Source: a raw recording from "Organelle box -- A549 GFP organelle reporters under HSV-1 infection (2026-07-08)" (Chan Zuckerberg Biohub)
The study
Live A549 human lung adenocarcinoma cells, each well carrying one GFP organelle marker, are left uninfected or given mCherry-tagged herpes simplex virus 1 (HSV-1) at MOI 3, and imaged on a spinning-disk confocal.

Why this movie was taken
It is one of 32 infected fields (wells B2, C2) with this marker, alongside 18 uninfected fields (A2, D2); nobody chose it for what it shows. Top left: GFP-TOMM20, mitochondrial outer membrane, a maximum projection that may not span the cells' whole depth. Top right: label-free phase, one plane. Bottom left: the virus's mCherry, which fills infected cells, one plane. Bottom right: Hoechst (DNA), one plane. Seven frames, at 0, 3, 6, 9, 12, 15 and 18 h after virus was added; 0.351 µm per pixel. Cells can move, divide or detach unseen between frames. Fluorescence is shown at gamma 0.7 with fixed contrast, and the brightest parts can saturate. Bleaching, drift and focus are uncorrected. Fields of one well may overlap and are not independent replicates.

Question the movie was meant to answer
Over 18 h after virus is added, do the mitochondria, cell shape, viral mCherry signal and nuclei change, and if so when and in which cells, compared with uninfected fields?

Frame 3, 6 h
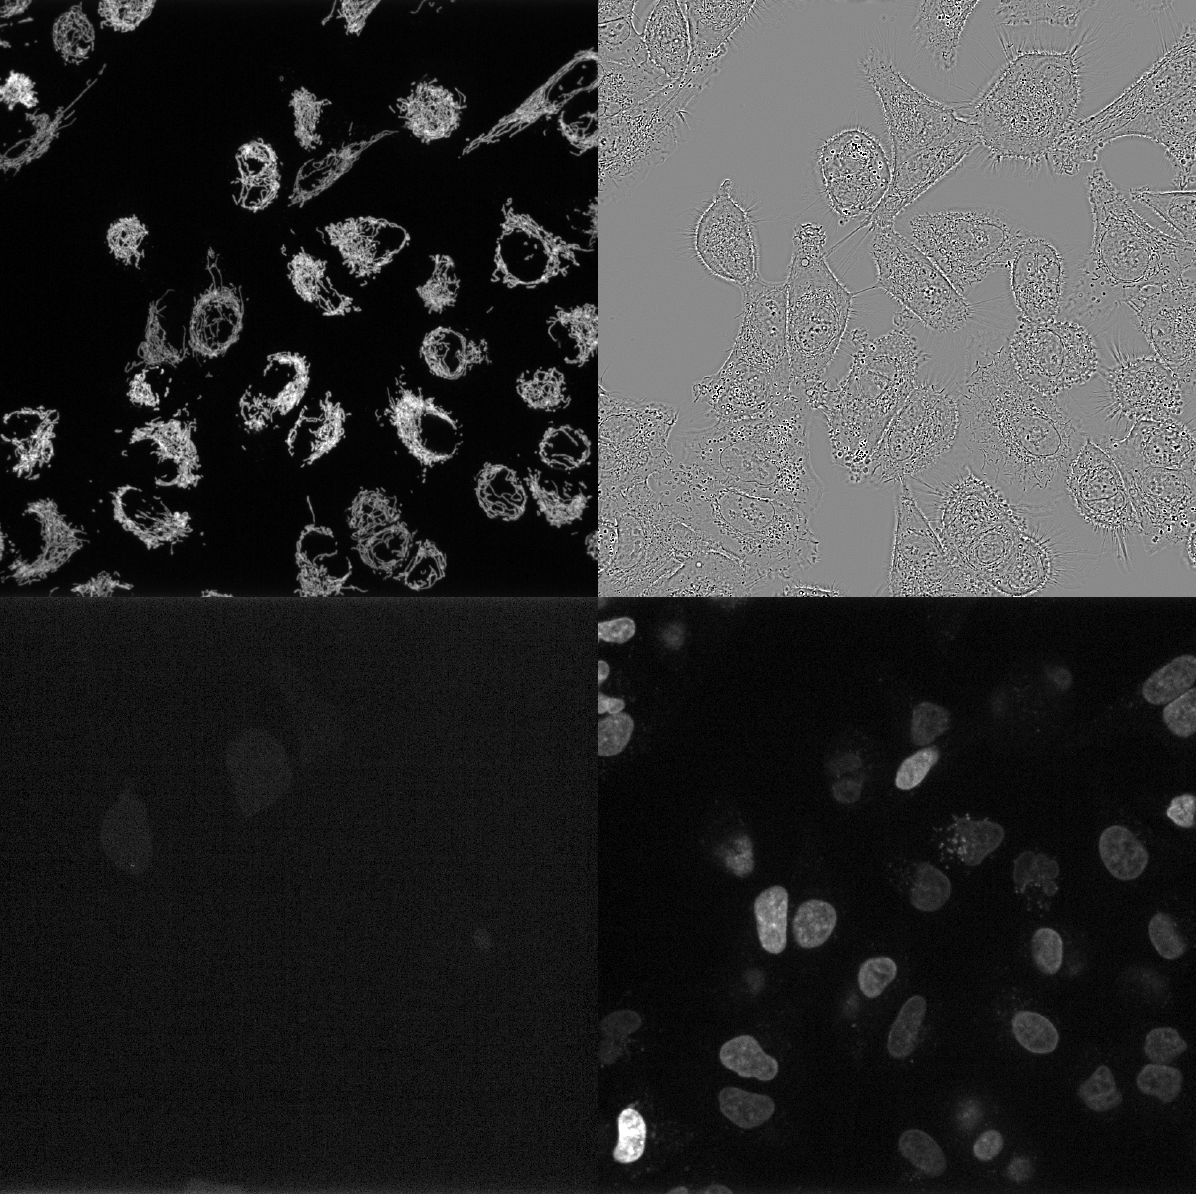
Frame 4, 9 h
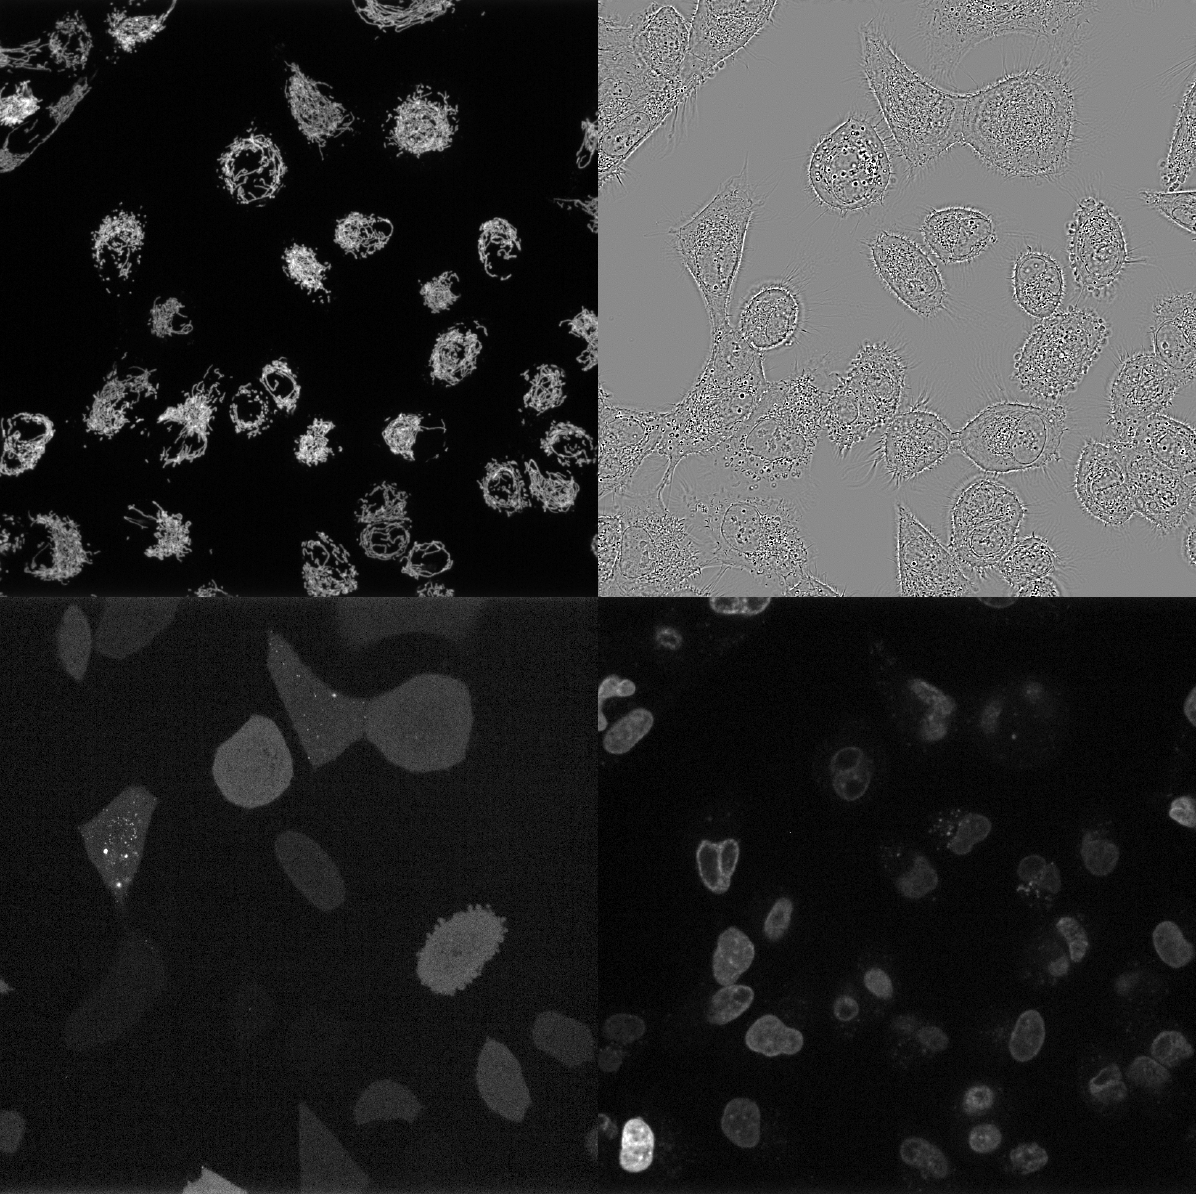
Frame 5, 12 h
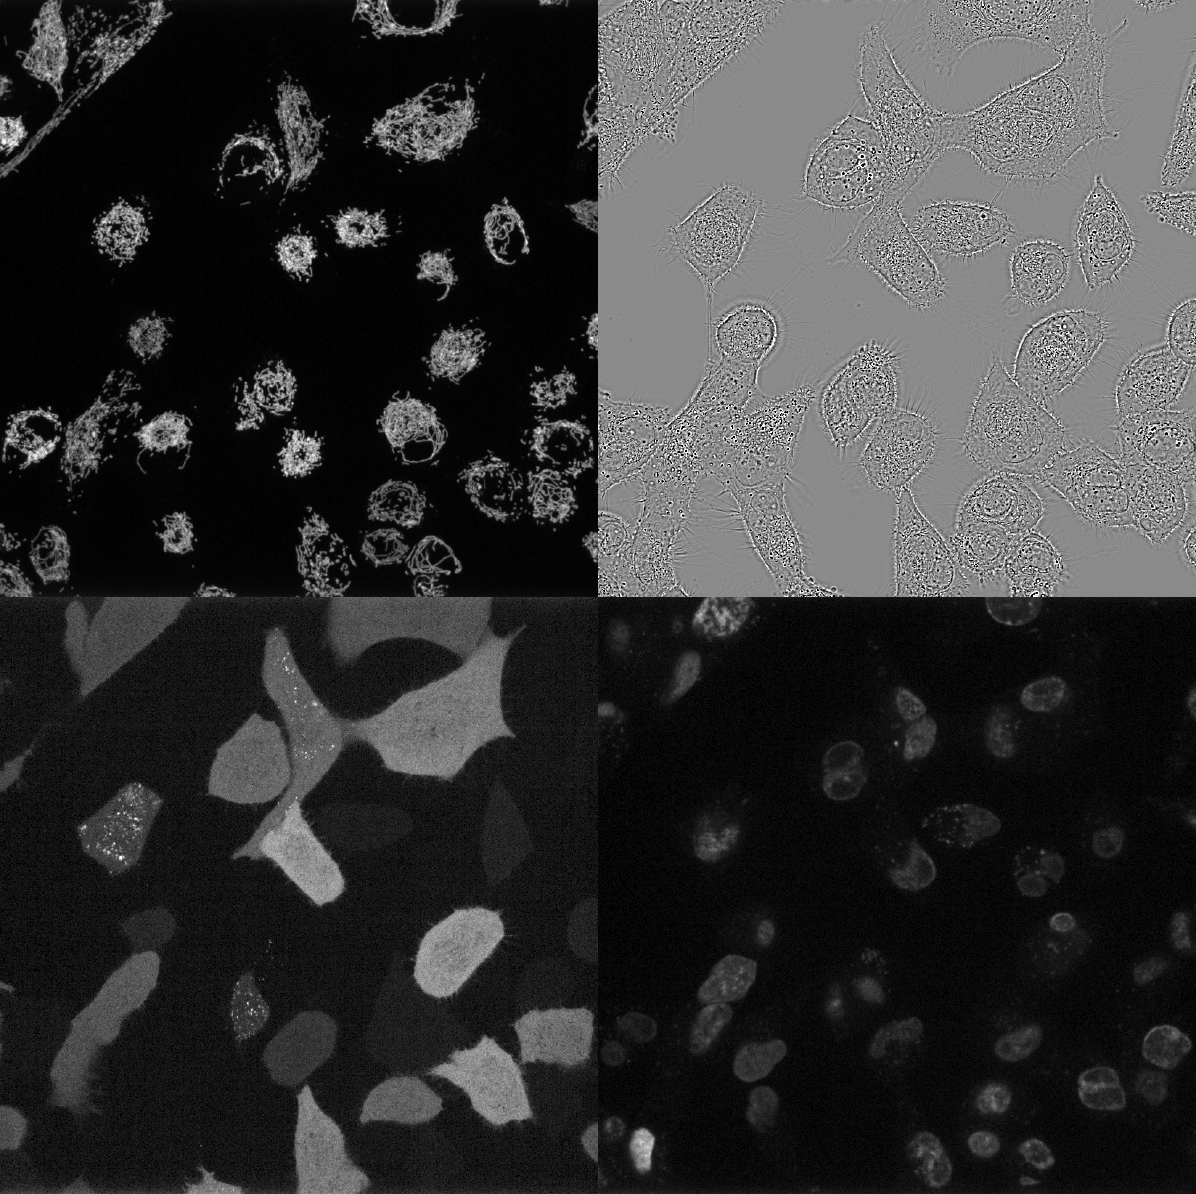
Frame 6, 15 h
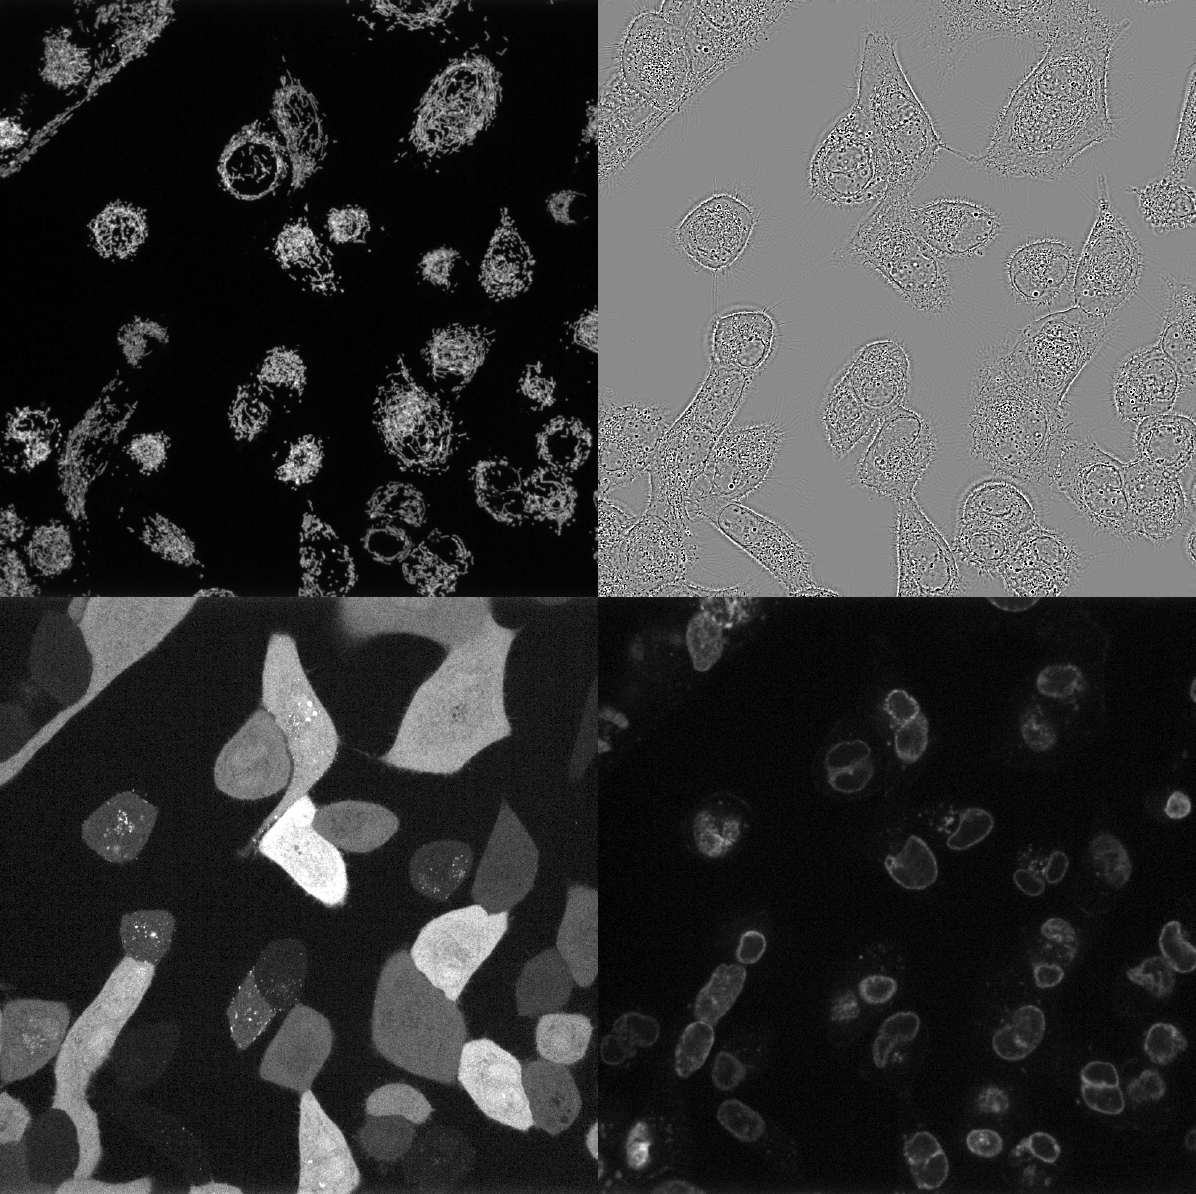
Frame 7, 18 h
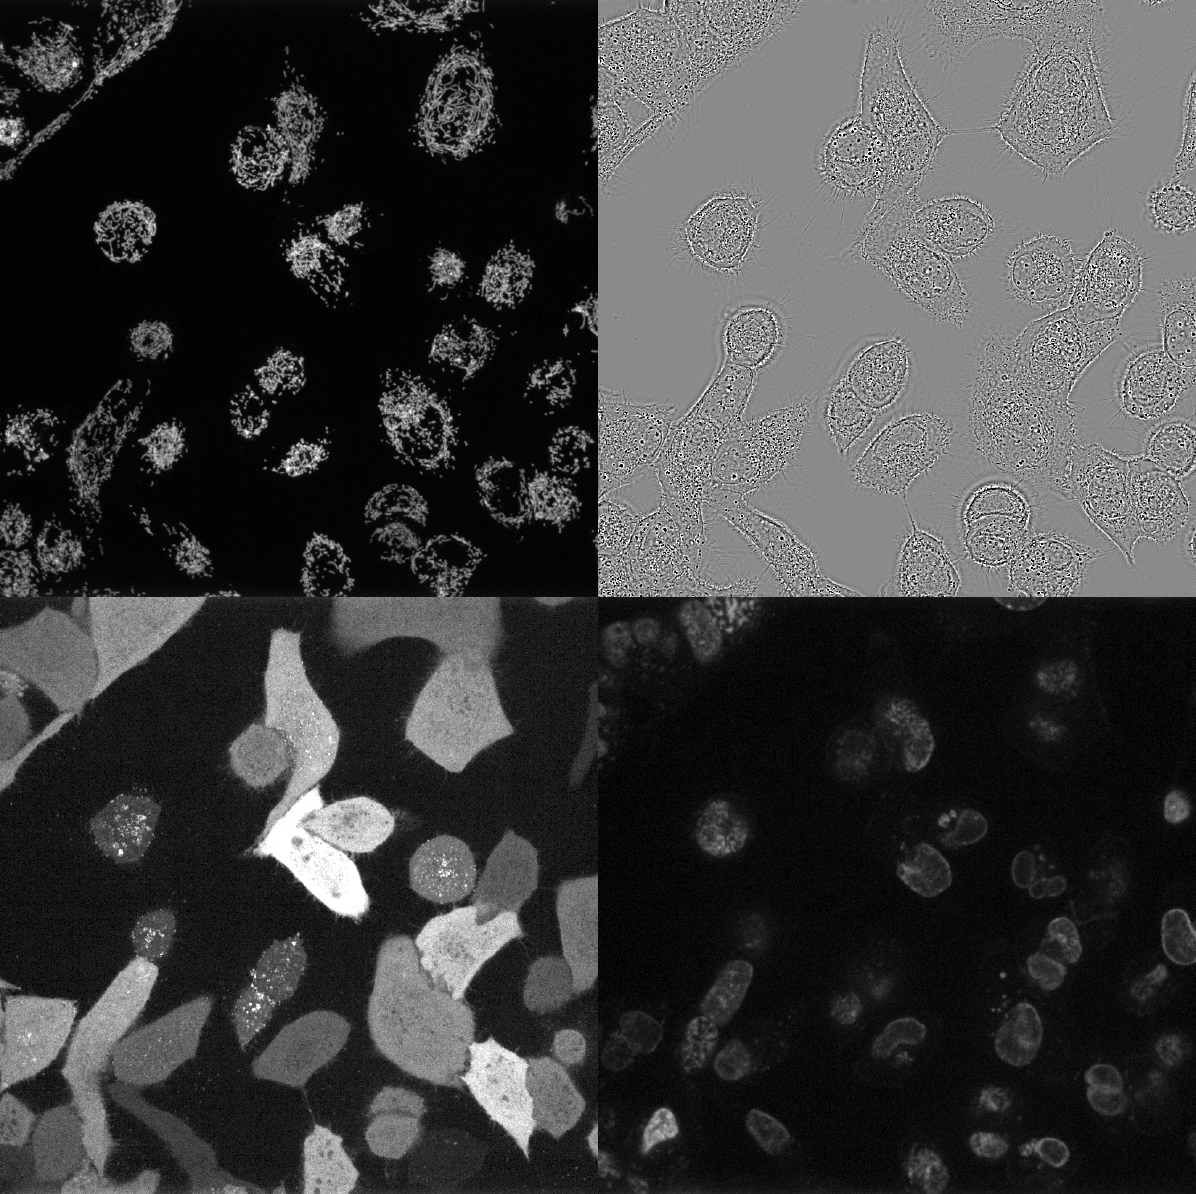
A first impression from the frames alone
A distinct class of infected cell keeps diffuse viral mCherry low while loading it into bright puncta. Frames: these cells carry many bright mCherry puncta on a weak diffuse signal, while adjacent cells reach much higher diffuse mCherry with few or no conspicuous puncta, so puncta do not simply scale with expression. The tethered cell was among the first to report (6 h), had puncta by 9 h, and was still dim and punctate at 18 h. Known: mCherry resists acid and proteases and persists in lysosomes. Inference: these cells may combine restrained viral expression with high autophagic or lysosomal turnover, which would make the puncta a live mark of a restrictive or abortive state. Aggregation, or uptake of reporter from neighbours, could also explain them; uptake is less likely in the tethered cell, which had diffuse reporter before most neighbours did.

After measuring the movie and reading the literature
Viral reporter dots do not mark restrained infection
Some herpes-infected cells gather the virus's red label into bright dots, but 12 of 19 dotted cells that were followed ended as bright as or brighter than the typical infected area around them, so the dots alone do not mark a cell that is holding the virus back.

Two tests that the class claim needs were not run: a per-cell search for two populations, because segmentation merged touching cells, and a comparison of growth with non-punctate cells matched for size and brightness. No lysosome, capsid or viral genome marker was imaged.

A cell that keeps a virus in check might hold viral product down and send what it makes to lysosomes. The first reader proposed that four dim cells full of red dots are such cells. The dots are real: they are visible from 9 h, recur in 3 of 3 other infected fields, and the detector finds none in 2 of 2 uninfected fields. They were recorded in a single plane, so projection did not make them.

Three of the four named cells end below their field's median, and the fourth rises from 81 to 309 within 3 h and reaches it. Of 19 punctate cells followed by eye, 12 finished at or above the median and 7 below. The main field by itself leans the other way, with 4 of 6 below. The most heavily punctate B_2_8 cell at 9 h climbed from 124 to 776.

Across cell-interior blocks, dots and diffuse signal were uncorrelated at every time, as the reader suspected. Yet strong dots were denser in intermediate than in bright cells at 12 and 15 h, and by 18 h few of the most punctate blocks were among the brightest. Masking is not the whole reason, since transplanted dots stayed detectable up to moderately bright hosts. So dots may be commoner at a middle brightness at some times, but they do not tell which cell will stay low.

What the dots are is untested. In 2 of 9 cells measured they gather in nuclei, most strongly in the B_2_8 cell (74% of dots in 30% of area), which lysosomes would not give. Tagged HSV-1 capsid protein forms such nuclear flecks and aggregates (PMC3432071), but this virus's tag is not named. Pooled over all cells, dots slightly avoid nuclei, so for the named cells lysosomal storage of durable mCherry (PMC10085801) is about as likely, and would need no restriction. The tethered cell's DNA is pressed to the rim of two hollow compartments at 9 h, a known lytic change (PMC7948757), which argues against abortion in that one cell; I did not score uninfected nuclei for it.

What remains is modest: in four of 32 infected fields, two from each of two wells, reporter dots vary between neighbours and should not be read alone as a mark of restraint.

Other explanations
1. Lysosomal or autophagic accumulation of mCherry without restriction of the virus (about 0.35, nearly equal to the lead, and the better fit to the cytoplasmic dots in the named cells). For: mCherry-type proteins resist acid and lysosomal proteases (PMC10085801); most spots are outside nuclei. Against: nuclear granules in 2 cells; no overlap with Hoechst spots, though these are not a proven lysosome marker. Untested: LAMP1, LC3, lysosome inhibition.

2. Restrictive or abortive state, as the reader proposed (about 0.07). For: 3 of 4 named cells and 4 of 6 tracked in the main field stay below the median; strong spots are commoner in intermediate than bright cells at 12 and 15 h. Against: 12 of 19 overall do not stay low; block correlations near zero; advanced nuclear change in the tethered cell. Untested: viral genomes, late proteins.

3. Aggregation of mCherry (about 0.1). For: coarse bodies. Against: no rise with concentration, though misfolding need not give one.

4. Uptake from neighbours (about 0.05). For: central-lower pair and cap touch other reporters. Against: the isolated tethered cell reported by 6 h; nuclear granules.

5. Imaging artefact. mCherry and Hoechst are single planes, so projection or averaging did not create the dots. Zero spots in uninfected fields excludes fixed noise and general autofluorescence; infection-induced autofluorescence is not excluded. One plane can miss dots lying elsewhere in apparently dot-free cells, and nuclear overlap is only in that plane. GFP is a maximum projection, so its negative overlap test is weak. Saturation hides dots in the brightest cells at 15-18 h; downsizing can merge small dots.

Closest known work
Nearest: PMC3432071 (opened, passages): HSV-1 with fluorescent VP26 shows capsid-sized flecks in nucleus and cytoplasm, and nuclear aggregates varying with tag, cell type and stage. Same: nuclear granules, coarse bodies, variation. Differs: tag known, capsid antibodies, Vero and other cells. Left as new: only that dots and diffuse reporter are largely uncoupled in A549 live cells here.
PMC3416809 (opened, passages): gro29 cells with raised basal autophagy hold mRFP-VP26 in LC3-positive vesicles and yield little virus. Closest to the reader's idea. Differs: mutant mouse line, tagged capsid, LC3 marker.
PMC7948757 (opened, passages): eYFP-ICP0/gC-mCherry HSV-1; chromatin displaced to the nuclear edge, late protein to juxtanuclear domains then plasma membrane, stages vary between cells. Differs: known tags.
PMC6570482 (opened, passages): single-cell HSV-1 variability; antiviral response in rare abortively infected cells. Differs: no puncta in the passages returned.
PMC12153267 (opened, passages): late protein against progeny yield, heterogeneous. Differs: sorted cells, no puncta in the passages returned.
PMC10085801 (opened, passages): red proteins persist in lysosomes. Differs: worm, no virus.

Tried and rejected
Watershed cell segmentation merged touching cells; its per-cell counts were not used. A first density script returned nothing. Raw absolute spot density rose with brightness, but counting negative peaks showed much of that was shot noise. Relative-contrast spots fall with brightness (2.4-4.0 per 1000 px at diffuse 25-50, 0.1-0.3 at 550-750); this favours the reader but the threshold itself scales with brightness, so it was not counted for or against. Pixel ranks in a check include cell halos and were replaced by eroded-mask quartiles. Hoechst and GFP overlap were negative with no lysosome positive control. Bimodality, matched growth, and ring-chromatin frequency in uninfected nuclei were not tested.

